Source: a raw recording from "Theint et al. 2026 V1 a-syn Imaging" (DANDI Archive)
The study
Lewy body dementias involve alpha-synuclein aggregates in cortical neurons and impaired visual perception. Thy1-jRGECO1a mice were injected in primary visual cortex (V1) with alpha-synuclein pre-formed fibrils, which seed aggregates, or a control solution, and imaged awake through a cranial window over the following months.

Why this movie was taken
It is one of many recordings of spontaneous or grating-evoked activity made at intervals after injection, and was not chosen for what it shows. Mouse 301, awake and head-fixed, faces a black screen 1 month after injection; which injection it received is not stated. Two-photon imaging of upper-layer V1 shows jRGECO1a, a red calcium indicator that brightens in neurons and their processes when they fire; aggregates are not reported. Left: fluorescence at fixed contrast. Right: same field, dF/F against each pixel's 30th percentile in this clip, 0% black to +86% white, smoothed; faint flickering grain is photon noise. The clip is a 60 s excerpt of a recording five times longer: 150 frames, 0.4 s apart, each averaging four raw frames (10 Hz), so fast events blur. Pixels 1.1 µm. Frames are rigidly aligned; depth motion and bleaching are uncorrected. The view may be rotated or mirrored.

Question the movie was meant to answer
What spontaneous activity do V1 neurons show without a visual stimulus, in which cells and when?

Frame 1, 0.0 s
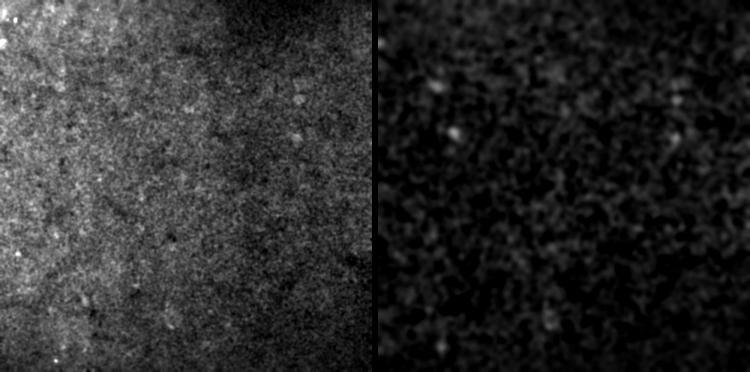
This is upper-layer primary visual cortex of an awake mouse, where excitatory pyramidal cells sit in a dense neuropil of dendrites and axons. The Thy1 promoter drives jRGECO1a mainly in a subset of pyramidal neurons, so inhibitory cells and glia are largely unseen. When a neuron spikes, voltage-gated channels admit calcium and the indicator brightens; the signal outlasts the spikes only briefly, falling by half in about 0.1-0.2 s in layer 2/3 of Thy1-jRGECO1a mice (PMC6181368). With only a black screen to view, firing should come mostly from recurrent cortical input, thalamic drive and behavioural state. The recording asks which cells fire, how often and whether together. Seeded alpha-synuclein could alter this, but the injection here is unknown.

At this moment the network is mostly quiet, with sparse activity. A handful of compact spots, about the size of cell bodies, stand above their own baseline in dF/F, the clearest in the close-up; two neighbouring ones on the opposite side of the field match faint round somata in the raw image. These neurons probably fired just before or during this frame. The neuropil lies only about 5% above its own baseline. The brightest raw puncta are mostly not elevated in dF/F, so they are probably steady indicator deposits, since jRGECO1a accumulates in lysosomes (PMC4846379), rather than firing cells.

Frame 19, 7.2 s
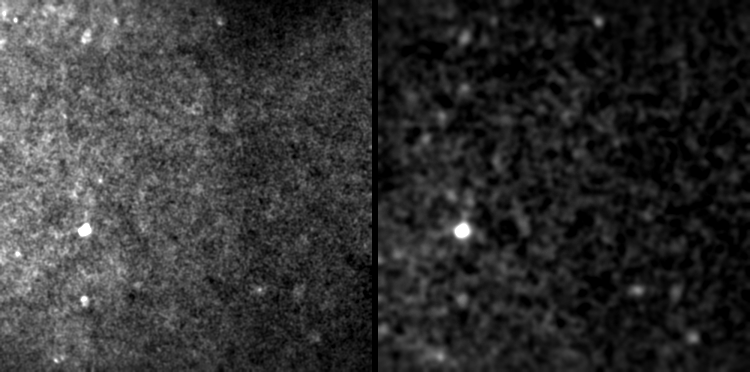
The network keeps firing sparsely and asynchronously, with different neurons taking turns. About a dozen cells are elevated near 1.2 s, few at 2.4 s, and a mostly different handful at 6.0 s. One soma, at baseline at 6.0 s, jumps at 6.4 s and keeps climbing to the top of the dF/F scale through 7.2 s. A rise this large and sustained probably reflects a burst, with calcium entry from successive spikes outpacing clearance. Its neighbours do not join it with anything comparable, arguing against a local synchronous event.

Some cells fire repeatedly: one with a dark, indicator-poor nucleus is raised at 1.2 s and weakly again at 3.6 s. A spot near the bursting cell looks bright in the raw image but weak in dF/F; such cells may carry jRGECO1a trapped in lysosomes, which raises resting brightness and shrinks the response (PMC4846379), though steady firing could also raise its baseline. The neuropil is about 6-7% above baseline at 1.2 and 7.2 s, perhaps from shared input, though depth motion could do this. One edge punctum fluctuates, so the earlier reading of the bright puncta as steady does not hold for all.

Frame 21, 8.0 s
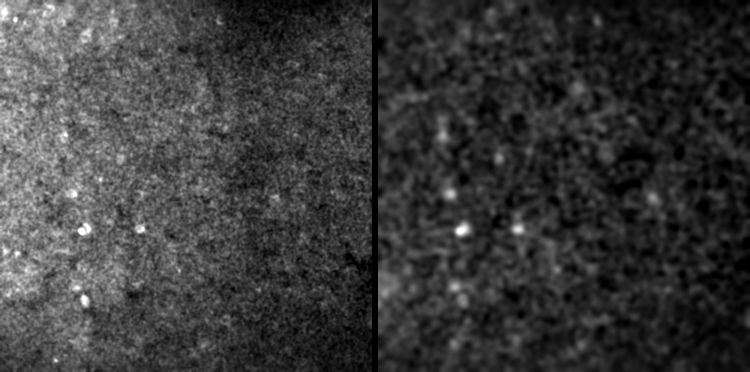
The burst in the strongest soma continues until 7.6 s, still at the top of the dF/F scale, then falls by about a third at 8.0 s. This is the profile expected when spiking slows and pumps and exchangers clear calcium. A small neighbour, faint at 7.2 s, is stronger at 7.6 and 8.0 s, and another cell nearby rises only at 8.0 s. So the burst does have active neighbours, though their onsets are staggered rather than synchronous, and this one sequence cannot show that one cell drove another.

Across the field, an elongated signal, perhaps a soma with its proximal dendrite, appears at 7.6 s; by 8.0 s only one end remains clearly raised.

The larger event at 8.0 s is in the neuropil, which doubles its rise in one step, from about 6% to 13% above baseline across the whole field. Shared synaptic input could do this, as neuropil in mouse V1 fluctuates coherently over at least 200 µm while somata follow it only weakly (PMC5519560). The rise also reaches a dark, probably vessel-shadowed patch, and the bursting soma looks split, so tissue motion may add to it.

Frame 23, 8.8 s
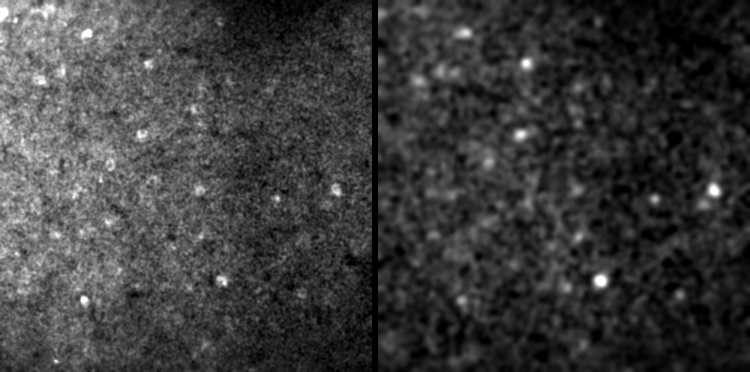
The network passes from a brief somatic lull into its most widespread coactivation so far in these notes, and the neuropil is raised before the cells. By 8.4 s the bursting soma is down to about a quarter of its peak and its late-rising neighbour is back at baseline, leaving only a few cells raised. At 8.8 s about a dozen mostly different cells are up across the field, two near the top of the dF/F scale. Several show a bright cytoplasmic ring around an indicator-poor nucleus, marking them as neurons. One of them was already faintly raised at 8.4 s, so onsets are not all identical, though 0.4 s sampling cannot order the rest.

The neuropil holds at about 13% above baseline from 8.0 through 8.8 s, its highest level so far, so distributed synaptic input probably built up first and a sparse subset of neurons then crossed threshold. Shared recurrent input or arousal could supply it, although in complete darkness running by itself leaves most V1 excitatory neurons unresponsive (PMC5030095).

The faint background pattern of the tissue also changes at 8.0 s, so a small depth shift may contribute, but the strongest somatic rises favour real firing.

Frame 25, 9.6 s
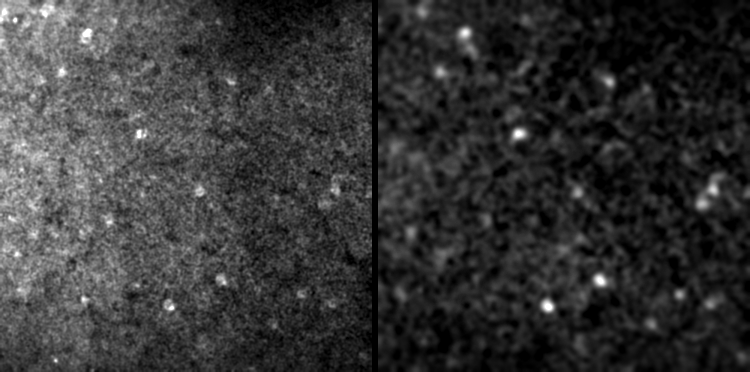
The coactivation does not shut off as a unit. It breaks up into staggered activity as some neurons quiet and others take over, all on a neuropil that stays high, easing only from about 13 to 10% above baseline by 9.6 s. The strong soma in the lower field declines only partly through 9.6 s, as expected while weaker spiking continues. A cell only weakly raised at 8.8 s reaches the top of the dF/F scale at 9.2 s and falls by 9.6 s. Another, faint at 9.2 s, is among the brightest at 9.6 s, with a cytoplasmic ring in the raw image. These separate peaks favour individual bursts on a shared background of excitation, probably recurrent, over one synchronous volley.

One ring-shaped soma dims to about half at 9.2 s and returns at 9.6 s, probably a pause between two bursts, while another bright cell drops to under a third of its peak within 0.4 s. Half-decay of 0.1-0.2 s in these mice (PMC6181368) allows falls this fast, so the turnover need not be motion.

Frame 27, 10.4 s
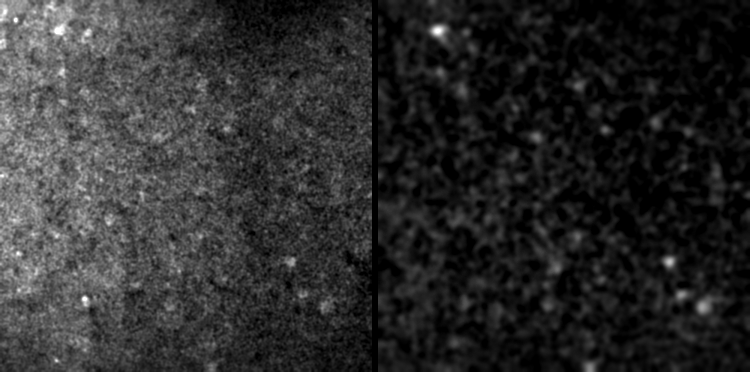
The widespread coactivation subsides over the same second as the neuropil. The two strong lower-field somata fall to about half by 10.0 s and lower still at 10.4 s, while the bright central cell in the close-up is back at baseline by 10.0 s. Spiking has probably slowed as shared excitation waned: the neuropil sinks from about 10% above baseline at 9.6 s to 8% and then 5% at 10.4 s. Losses of this speed are within reach of fast calcium clearance once firing stops, so they do not need a focus change, although a small one is possible.

Activity continues in local groups with staggered timing. Near one corner, a neuron active through 10.0 s fades as a neighbour, weakly raised then, reaches the top of the dF/F scale at 10.4 s. In the opposite corner, two weakly active cells strengthen at 10.0 s and remain raised, and a third joins at 10.4 s. Common input or mutual excitation could explain this.

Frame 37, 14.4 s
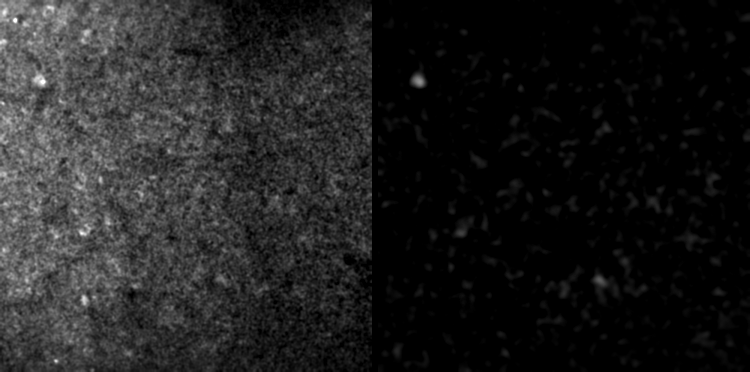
The network rebounds briefly, then returns to sparse, staggered firing before nearly all visible signal falls away. At 10.8 s about nine cells are strongly raised again. One is the third member of the lower corner group, which climbs from half height at 10.4 s to its peak at 10.8 s, holds it to 11.6 s while its partners fade, then halves with each 0.4 s frame. This is a clear calcium transient: sustained spiking, then clearance. A distant soma rises from near baseline to the top of the dF/F scale between 11.2 and 11.6 s and is still there at 12.4 s, suggesting sustained bursting. It is weaker at 13.2 s and recovers by 13.6 s, from renewed spiking or a focus change. Another neuron, weakly raised from 12.4 s, peaks at 13.2 s and is gone by 13.6 s, when a diffuse patch rises elsewhere in the close-up, perhaps local dendrites and somata.

By 14.4 s only the sustained soma stands out clearly. The neuropil drops about 6% in that single frame, everywhere at once and even in a dark, probably vessel-shadowed patch, while bright puncta dim and a dark streak appears. Tissue motion therefore probably explains much of this apparent silence.

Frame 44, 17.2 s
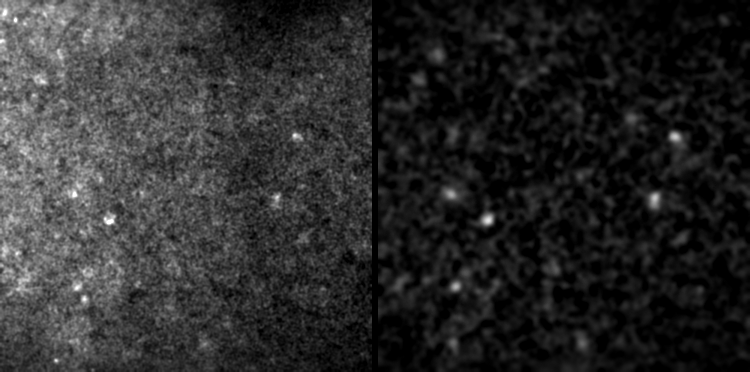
The network shifts from one dominant burster to a small, distributed set of neurons. The soma that stood out at 14.4 s reaches the top of the dF/F scale by 14.8 s, stays strong through 16.4 s, then halves by 16.8 s and is fainter still at 17.2 s. Repeated bursting probably kept its calcium high for several seconds until spiking slowed and clearance took over.

As it wanes, others are recruited in staggered order. In a lower cluster, a ring-shaped soma builds from 16.0 to 16.8 s and an adjacent cell follows, outlasting it at 17.2 s. Across the field, a weakly active neuron strengthens over about a second, and another joins at 16.8 s. Two more cells, one with a clear cytoplasmic ring, appear only at 17.2 s. Loosely shared recurrent excitation could explain this sequence, but it does not show that one cell drives the next.

The neuropil recovers by 15.2 s without widespread somatic firing, supporting tissue motion as a contributor to the apparent silence at 14.4 s; some of the dominant soma's initial rise may be refocusing.

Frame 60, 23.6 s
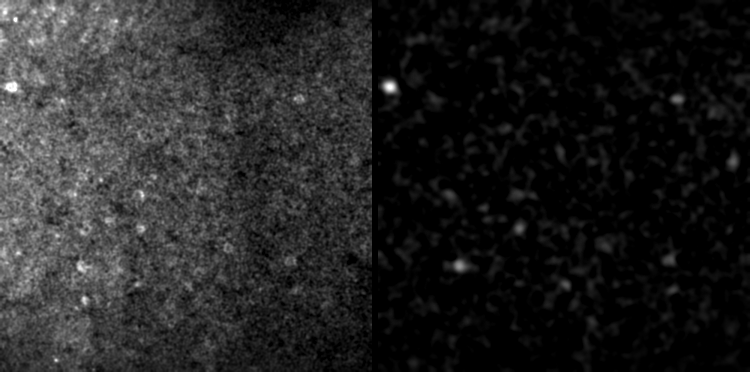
The network keeps firing sparsely with no field-wide burst, and individual neurons now clearly return to activity after pauses. One of the two cells that first rose at 17.2 s stays bright through 18.8 s, is near baseline from 19.2 to 20.4 s, then is bright again at 21.6 s. The lower-cluster neuron that outlasted its neighbour at 17.2 s instead fades by 18.4 s and climbs again to a peak at 20.8 s. Near the opposite edge, a weakly raised soma at 18.4 s returns at 22.4 s to the top of the dF/F scale. Recovery at the same positions, at different times in different cells, favours separate spiking episodes over one shared focus change.

Other cells fire in repeated bursts. One near that edge peaks at 19.2-19.6 s, dips, and flares again at 21.2 s, while a ring-shaped soma is raised at 22.0 and again at 23.2 s. By 23.6 s a new edge soma dominates, probably bursting while most others are weak.

The neuropil is highest, about 6% above baseline, at 20.0 s, when more somata than usual are modestly raised, and falls below baseline by 22.8 s. Shared synaptic input could rise and wane this way, but depth motion remains possible.

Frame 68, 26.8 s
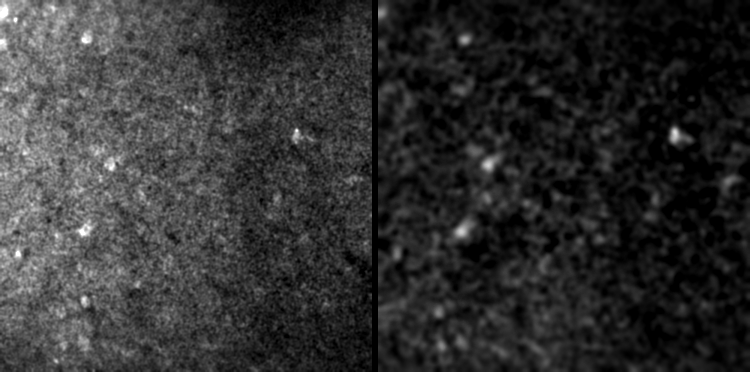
Activity passes from two strong bursters to a loose relay of other neurons, still without field-wide synchrony. The edge soma stays bright at 24.0 s while a lower-cluster neuron, already raised at 23.6 s, reaches the top of the dF/F scale. The edge soma is near baseline by 24.4 s, whereas the lower one roughly halves at 24.4 s and again at 24.8 s, so each stops in its own time. Both falls fit calcium clearance with this fast indicator once bursting ends.

A neighbour of that lower cell, weak at 24.8 and 25.2 s, peaks at 25.6 s together with a second nearby soma. The second then fades steadily, while the first dims at once and brightens again by 26.8 s. This divergence favours separate spiking episodes within locally shared excitation. Across the field, one neuron is bright briefly at 25.2 s, and another rises by 26.4 s.

At 26.8 s the neuropil jumps from baseline to about 7% above it, the largest single step so far, and one more soma appears. Shared synaptic input could cause this, but several active cells look stretched, so motion probably contributes; the side extension on one cell may be a dendrite or blur.

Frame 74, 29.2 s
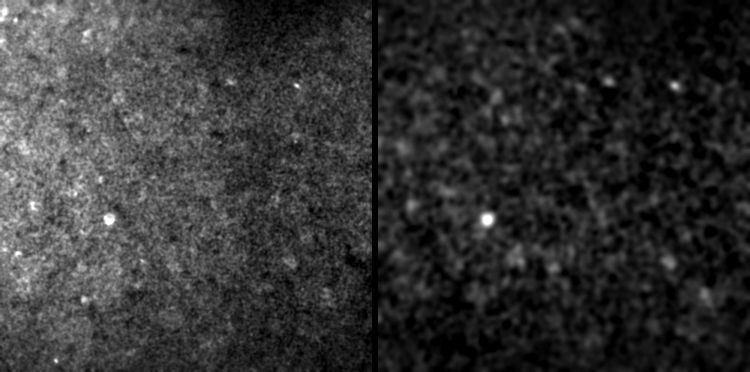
Somatic firing falls into a brief lull while the neuropil stays raised, then activity concentrates in one strongly firing neuron. Of three somata bright at 26.8 s, one is near baseline by 27.2 s and the other two drop to about half or less, as calcium clearance allows once spiking stops. A compact soma beside one of these positions flares at 27.6 s, from a brief burst or a focus change. By 28.0 s few cells are raised, yet the neuropil is still about 5% above baseline, so shared input had probably not disappeared but was reaching threshold in few cells.

Recovery is uneven. Weak, scattered cells appear at 28.4 s. A soma then at baseline is strongly raised at 28.8 s with a cytoplasmic ring, and reaches the top of the dF/F scale at 29.2 s. It is the neuron that fired at 17.2-18.8 s and again at 21.6 s, so it returns for a third strong episode; the two-step climb fits calcium summing across successive spikes. A distant cluster is weakly active at 28.8 s, with one member still faintly raised at 29.2 s. The neuropil climbs to about 9%, as high as at any time since 9.6 s, but no broad somatic recruitment follows by 29.2 s. Depth motion could contribute.

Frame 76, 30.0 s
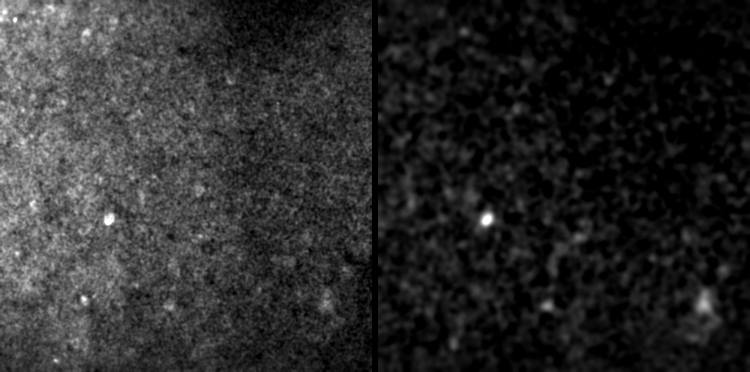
The dominant neuron keeps its calcium high while others fire briefly around it. It stays at the top of the dF/F scale through 30.0 s, probably because continued bursting replaces the calcium being cleared; saturation of the scale hides whether its firing rate changes.

At 29.6 s a distant neuron, weakly raised before, reaches the top of the scale with a clear cytoplasmic ring, while several scattered somata also strengthen. This looks like brief, partial coactivation, perhaps from shared recurrent input. By 30.0 s the ring-shaped cell keeps only about a fifth of its peak, a fall within reach of fast calcium clearance after a short burst. The neuropil eases at the same time, from about 7 to 3% above baseline, as if shared drive were waning. The dominant soma looks slightly stretched, so a little motion may contribute.

One lower soma fades more gradually. Near the far edge, a broad signal strengthens instead, perhaps local dendrites or a soma just out of focus, so activity does not wane everywhere together.

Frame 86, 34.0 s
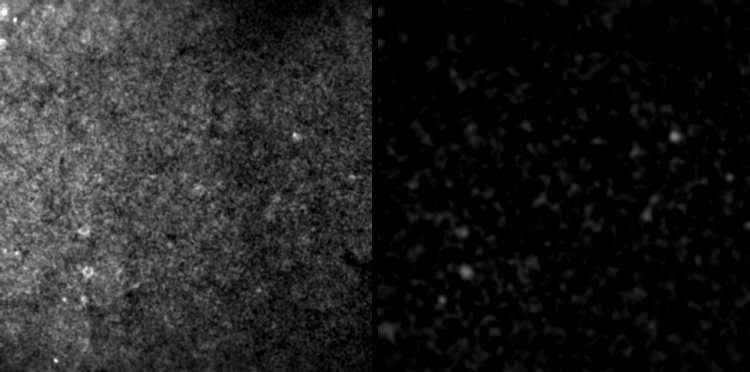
The network hands activity from one brief burster to the next, then sinks into another lull. The soma that dominated until 30.0 s halves with each 0.4 s frame and is near baseline by 30.8 s, the decay expected when bursting stops. As it fades, a scattered handful of other cells is raised at 30.4 s; one of them, ring-shaped, peaks at 30.8 s and is weak by 31.2 s. At 31.2 s two widely separated somata reach the top of the dF/F scale, yet by 32.0 s one is nearly gone while the other declines slowly, so they do not share one firing pattern.

Another soma, bright at 32.8 and 33.2 s, dips sharply at 33.6 s and is raised again at 34.0 s, which suggests a second short burst. Two edge signals peak in turn nearby, but sideways motion could mimic that.

By 34.0 s two ring-shaped neurons are modestly raised while the neuropil, brighter at 31.2 and 33.2-33.6 s, falls about 6% in one frame, in every part of the field and even in a dark, probably vessel-shadowed patch. Shared input may have waned, but a previously steady lower punctum has dimmed and a dark streak has appeared, so a depth shift probably exaggerates this quiet.

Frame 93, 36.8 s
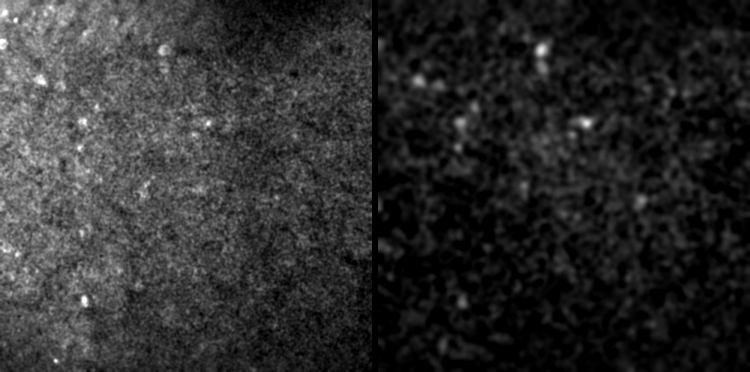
The network climbs out of its lull in relay, then briefly recruits a wider group. The upper of two ring-shaped neurons, weak at 34.4 s, strengthens at 34.8 s, nears the top of the dF/F scale at 35.2-35.6 s and is almost at baseline by 36.4 s. This rise and fall over about two seconds fits a burst followed by calcium clearance. As it fades, a more central soma takes over, raised from 36.0 s and peaking at 36.4 s, and a neuron moderately raised then strengthens further by 36.8 s.

At 36.8 s several scattered somata appear together, some in close pairs, and the neuropil between them brightens to about 6% above baseline. Shared recurrent input or arousal could do both. The lower punctum that dimmed at 34.0 s has recovered by 36.0 s, supporting the earlier depth-shift reading. It stays bright through 36.8 s, so that refocusing does not readily explain the late recruitment. The central soma falls to about a third of its peak within 0.4 s, as clearance allows if its first burst has ended.

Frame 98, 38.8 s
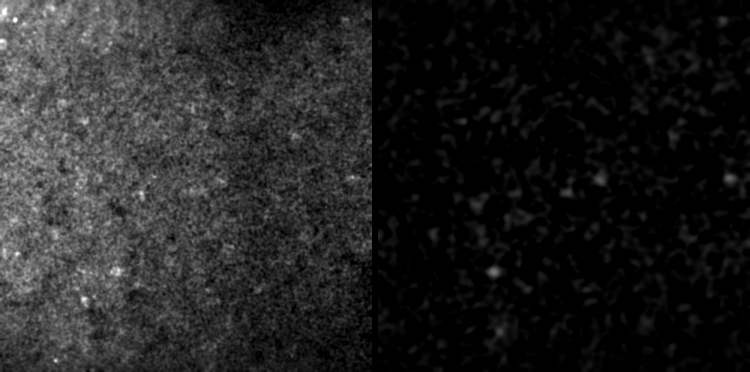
The wider recruitment peaks as a staggered volley and then gives way to near silence. The upper soma bright at 36.8 s is much dimmer by 37.2 s, while a weakly raised neuron reaches the top of the dF/F scale and two others brighten strongly. One of these is the central soma that had dipped at 36.8 s, so it bursts a second time. All three stay bright at 37.6 s, when a neuron in the lower corner joins them. Such overlapping bursts fit briefly shared recurrent excitation that each cell converts to spikes at its own time; the neuropil peaks with them, about 7% above baseline at 37.2 s. At 37.6 s a thin, slanting process also brightens, probably a dendrite carrying calcium or one moved into focus.

By 38.0 s all four neurons have dropped to about half at their old positions, and the neuropil has fallen to baseline with them, as if shared drive had waned. Halving in 0.4 s fits calcium clearance after firing stops, and the lower punctum stays bright through 38.4 s, arguing against focus loss during this decline. It dims by 38.8 s, so depth motion may deepen the final quiet, when only a few faint somata remain.

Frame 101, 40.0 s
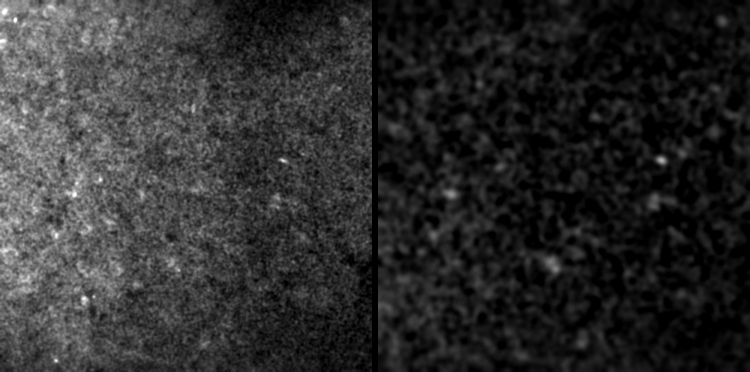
The network stays in its lull. Single neurons flicker weakly in turn while the neuropil recovers ahead of any broad firing. The soma still raised at 38.8 s fades by 39.2 s and is lost by 39.6 s, slowly enough to fit calcium clearance after a modest burst. A lower neuron is raised at 39.2 s, fades, and is faint again at 40.0 s. Across the field, another soma brightens at 39.6 s and weakens by 40.0 s, as two more appear elsewhere. None reaches the top of the dF/F scale, suggesting few spikes per cell.

The neuropil brightens from 39.6 s, most clearly at 40.0 s. Returning synaptic input that stays below spike threshold in most neurons could do this, but so could refocusing after the earlier depth shift. The narrow, sharp streak seen only at 40.0 s is thinner than a soma; it may be a short dendritic segment or a bright punctum smeared by motion, so it is weak evidence for firing.

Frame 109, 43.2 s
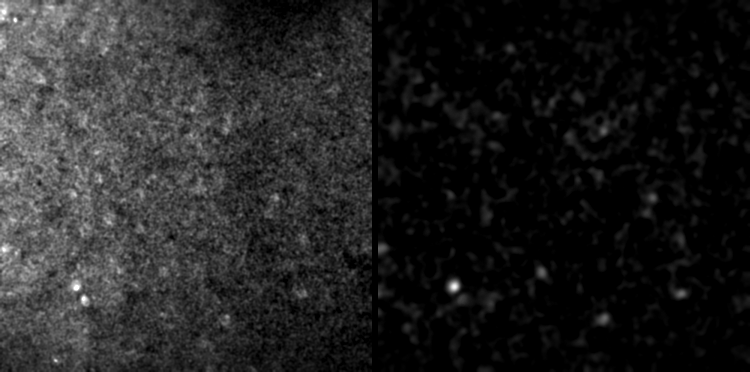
The network leaves its lull through a relay of single bursts, briefly recruits a wider group, then quiets again. The soma faintly raised at 40.0 s is bright by 40.4 s, fades to near baseline by 42.0 s, and is raised again at 42.4-42.8 s. This believable calcium transient followed by renewed spiking contrasts with two nearby somata, faint at 40.8 s, that are bright only at 41.2 s.

A distant neuron reaches the top of the dF/F scale at 41.6 s and holds it at 42.0 s, when several scattered somata are also active; it is the neuron that burst at 31.2 s, returning after about ten seconds. Because the neuropil brightens to about 7% above baseline at 41.6 s, before this recruitment peaks, shared synaptic input may have risen first.

One of the two somata seen at 41.2 s fades, then reaches the top of the scale at 42.8 s and remains bright at 43.2 s as the neuropil darkens. The punctum beside it stays bright, arguing against complete focus loss, though a small depth shift could deepen the quiet. The streak at 40.0 s is gone by 40.4 s, favouring motion or a small process over somatic firing.

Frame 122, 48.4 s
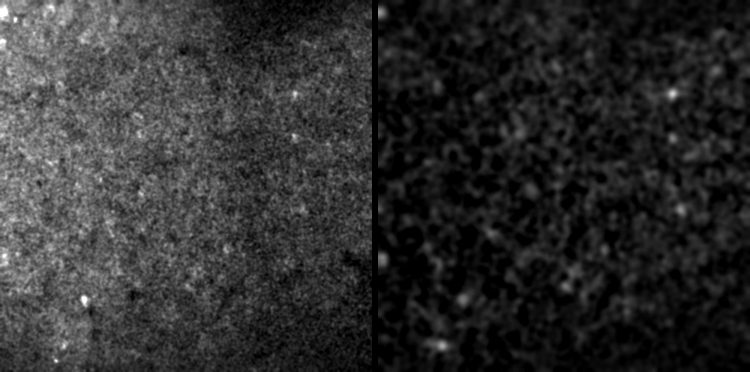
The network stays in sparse relay firing, with no strong burster replacing the lower soma, which is near baseline by 44.0 s. Scattered neurons, several ring-shaped, are modestly raised at 44.0 s, when the neuropil lies about 3% below baseline; a mostly different handful is raised at 44.8 s as the neuropil recovers, then most fade by 45.6 s. At 46.0 s two separated somata flare together, one ring-shaped, and both dim at 46.4 s. None stays at the top of the dF/F scale, suggesting short bursts of few spikes.

Some cells return to activity. A central soma is raised at 45.2-45.6 s, quiet at 46.8 s when another cell fires almost alone, and raised again at 47.6 s. A lower ring-shaped neuron, weakly active at 44.0 s, is weakly raised again at 47.6 s. Repeats at fixed positions favour real spiking.

By 48.4 s the neuropil brightens to about 7% above baseline across the field, yet only a few compact spots stand out. Widespread subthreshold synaptic input or arousal could do this, but the lower punctum is stretched, with a dark spot beside it, so motion probably contributes. Edge signals switching position by 46.8 s may also reflect motion.

